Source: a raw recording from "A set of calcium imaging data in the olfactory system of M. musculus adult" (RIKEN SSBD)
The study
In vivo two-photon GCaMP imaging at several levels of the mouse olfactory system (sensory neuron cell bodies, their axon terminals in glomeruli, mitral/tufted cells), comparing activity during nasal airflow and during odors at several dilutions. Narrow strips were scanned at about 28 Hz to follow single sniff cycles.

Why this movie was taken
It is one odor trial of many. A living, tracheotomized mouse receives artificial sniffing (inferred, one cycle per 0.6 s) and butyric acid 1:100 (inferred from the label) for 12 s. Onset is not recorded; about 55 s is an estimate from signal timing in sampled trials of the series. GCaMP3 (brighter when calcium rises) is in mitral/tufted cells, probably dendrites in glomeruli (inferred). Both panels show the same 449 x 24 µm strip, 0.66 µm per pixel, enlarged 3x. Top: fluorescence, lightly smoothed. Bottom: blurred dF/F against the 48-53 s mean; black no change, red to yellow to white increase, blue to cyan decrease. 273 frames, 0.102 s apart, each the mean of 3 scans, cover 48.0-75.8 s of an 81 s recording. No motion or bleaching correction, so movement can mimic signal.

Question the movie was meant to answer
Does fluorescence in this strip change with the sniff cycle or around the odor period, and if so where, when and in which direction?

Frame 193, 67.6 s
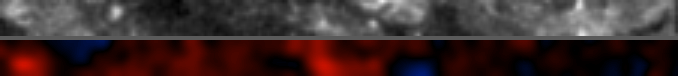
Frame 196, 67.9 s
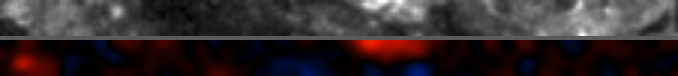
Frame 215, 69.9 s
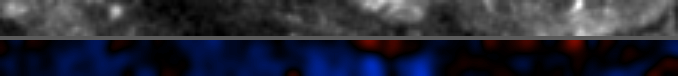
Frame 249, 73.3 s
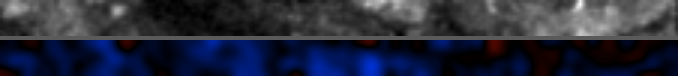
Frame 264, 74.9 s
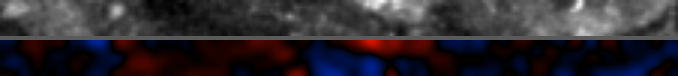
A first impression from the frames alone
After odor the flanking glomerulus gains a decaying pedestal, while its sniff-by-sniff swing stays about normal. Seen in the movie and notes: the patch climbs from about 10% below baseline at 67.4 s to about 30% above at 67.8 s. It then crests near 30% with troughs near 10%, a swing of about 20%, close to the 15-19% swing before odor. By 73-75 s, crests are about 10-15% and troughs slightly negative, so the swing is still similar. The rebound is therefore mostly an added tonic level that decays over about five seconds, riding on an airflow rhythm of nearly constant size; the notes call it an exaggerated rhythm. Inference: a tonic change, such as persistent depolarization or release from tonic inhibition, fits better than a higher gain of airflow-driven glutamate release. Several seconds is too long for GCaMP3 decay alone.

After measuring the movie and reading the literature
Glomerulus rebounds after odor: baseline rises more than rhythm
In four of four trials of one odor in one field, a smell-relay patch suppressed during the odor jumped above its earlier brightness afterwards and relaxed over seconds, while its sniff-by-sniff flicker returned to only 14-65% above its normal size.

The cause cannot be tested here: there is no input imaging, voltage, blank trial or second odor. What can be tested is the shape of the rebound, and there the reader is largely right.

The patch beside the central glomerulus is suppressed during the odor and overshoots at its end in 4 of 4 trials. In this movie the cycle mean goes from -0.26 early in the odor to +0.40 just after, then +0.25 and +0.13, while the sniff swing goes from 0.25-0.30 before, through 0.075-0.16 during, to 0.34 and then about 0.29. In the displayed dF/F units that is a 0.20 mean with a 0.19 swing, against a 0.14 swing before.

The rhythm is not quite normal. Early after odor the swing is 1.23, 1.65, 1.14 and 1.36 times its pre-odor value. It shrinks along with the mean in two trials and not in two, and in no trial in fixed proportion.

Could processing have produced this? Frames average three scans over 0.102 s, which slightly and equally reduces all swings. The strip cuts the patch at its edge, so vertical movement matters, but registration hardly changes the main movie and neighbouring tissue stays stable. FOV1_2 and FOV1_4 move more and are less secure. Indicator decay is too fast: the central glomerulus loses its signal in about 0.8 s.

Linear gain on the airflow response does not suffice in 3 of 4 trials: it would need a zero-signal floor at or below no light. FOV1_2 could be pure gain with a low floor. Floors read from the odor period predict swings of 0.53-0.87; 0.34-0.37 is seen. The same fit does detect growing swings in odor-excited glomeruli.

One result went against my first reading. The residual rhythm during odor is about 55-104 degrees off the old rhythm and closer to the bright neighbour's, with almost nothing left in the old phase. It may be leaked light. So I no longer claim that this patch's swing and mean recover together during suppression, and odor-period floors are insecure.

The added mean could be persistent depolarization, release from tonic inhibition, rebound of sensory input, or a saturating sniff drive blurred by GCaMP3. Published paired imaging found MT suppression usually mirrored in glutamate, which keeps sensory input open. 'Tonic' is therefore a description of the signal, not a shown current.

Rebound after odor inhibition is known in mouse juxtaglomerular neurons. What remains new is the split between a decaying pedestal and sniff amplitude in one glomerulus, one odor, four trials; the source paper could not be read.

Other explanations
1. Saturating sniff drive or longer firing per sniff: mean grows while the first harmonic saturates, with no true tonic current. For: GCaMP3 is slow, swing ceiling 0.3-0.5. Against: time above half-height barely changes in 3 of 4 (0.49 to 0.51, 0.50 to 0.48, 0.48 to 0.46), but rises 0.49 to 0.58 in FOV1_4; the indicator would hide much of it. About 25%, not excluded.

2. Sensory-input rebound, about 30%. For: PMC8059884 finds suppressive MT calcium nearly always matched by glutamate suppression. No input imaging here.

3. Residual odor exciting the patch at low dose, about 10%. Against: the central glomerulus is below baseline by 68 s and no rise precedes the drop at odor onset.

4. Movement or focus, below 5% for the pedestal. For: swing as a share of brightness is nearly constant in main (0.24-0.27), as multiplicative brightening would give; patch pattern correlation pre-post is only 0.83-0.87 in FOV1_4 and FOV1_2. Against: offset-locked in 4/4, confined to the patch, right tissue stable.

5. Pure linear gain of the airflow response: implausible in 3/4, open in FOV1_2; about 10%.

6. Removal of neighbour light at offset cannot raise the patch, since the neighbour dims then; baseline wander (about +/-0.1) is too small in main.

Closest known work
PMC3578271 (opened by passages): nearest. Odor-inhibited mouse juxtaglomerular neurons resume firing quickly and 4 of 7 rebound above prestimulus rate; 11% of responding glomerular regions were inhibited and 2% gave OFF responses. Same: rebound after suppression in the glomerular layer. Differs: other cell class; the passages read do not split sniff amplitude from mean. What is left as new is only that split, in M/T neuropil of one glomerulus.
PMC8059884 (opened by passages): paired glutamate and MT calcium; suppression mirrored in glutamate; tonic and respiration-coupled signals both exist. No rebound pedestal in the passages read.
PMC6597857 (opened by passages): artificial inhalation; small post-odor transients attributed to incomplete clearance.
PMC3610170 (opened by passages): offset responses in awake mice may follow sniff bursts; here the rhythm stays at about 0.60 s.
PMC7335155 (opened) and PMC11908152 (opened): no offset rebound in the passages or terms searched.

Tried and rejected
Motion: registration leaves main unchanged and trims FOV1_2 and FOV1_4. Focus: right tissue stable in main. Display scaling: rechecked in dF/F units. Sniff period: 0.594-0.600 s before and after in all four. Fixed-proportion decay: rejected by intercepts in 4/4. Withdrawn: joint recovery of patch swing and mean during odor, because the odor-period rhythm has another phase and may be leak. Phase comparison depends on the assumed period: pre-to-post shift is 16 degrees at 0.598 s, 36 at 0.597 and -25 at 0.600 in main. FOV1_3 not available.

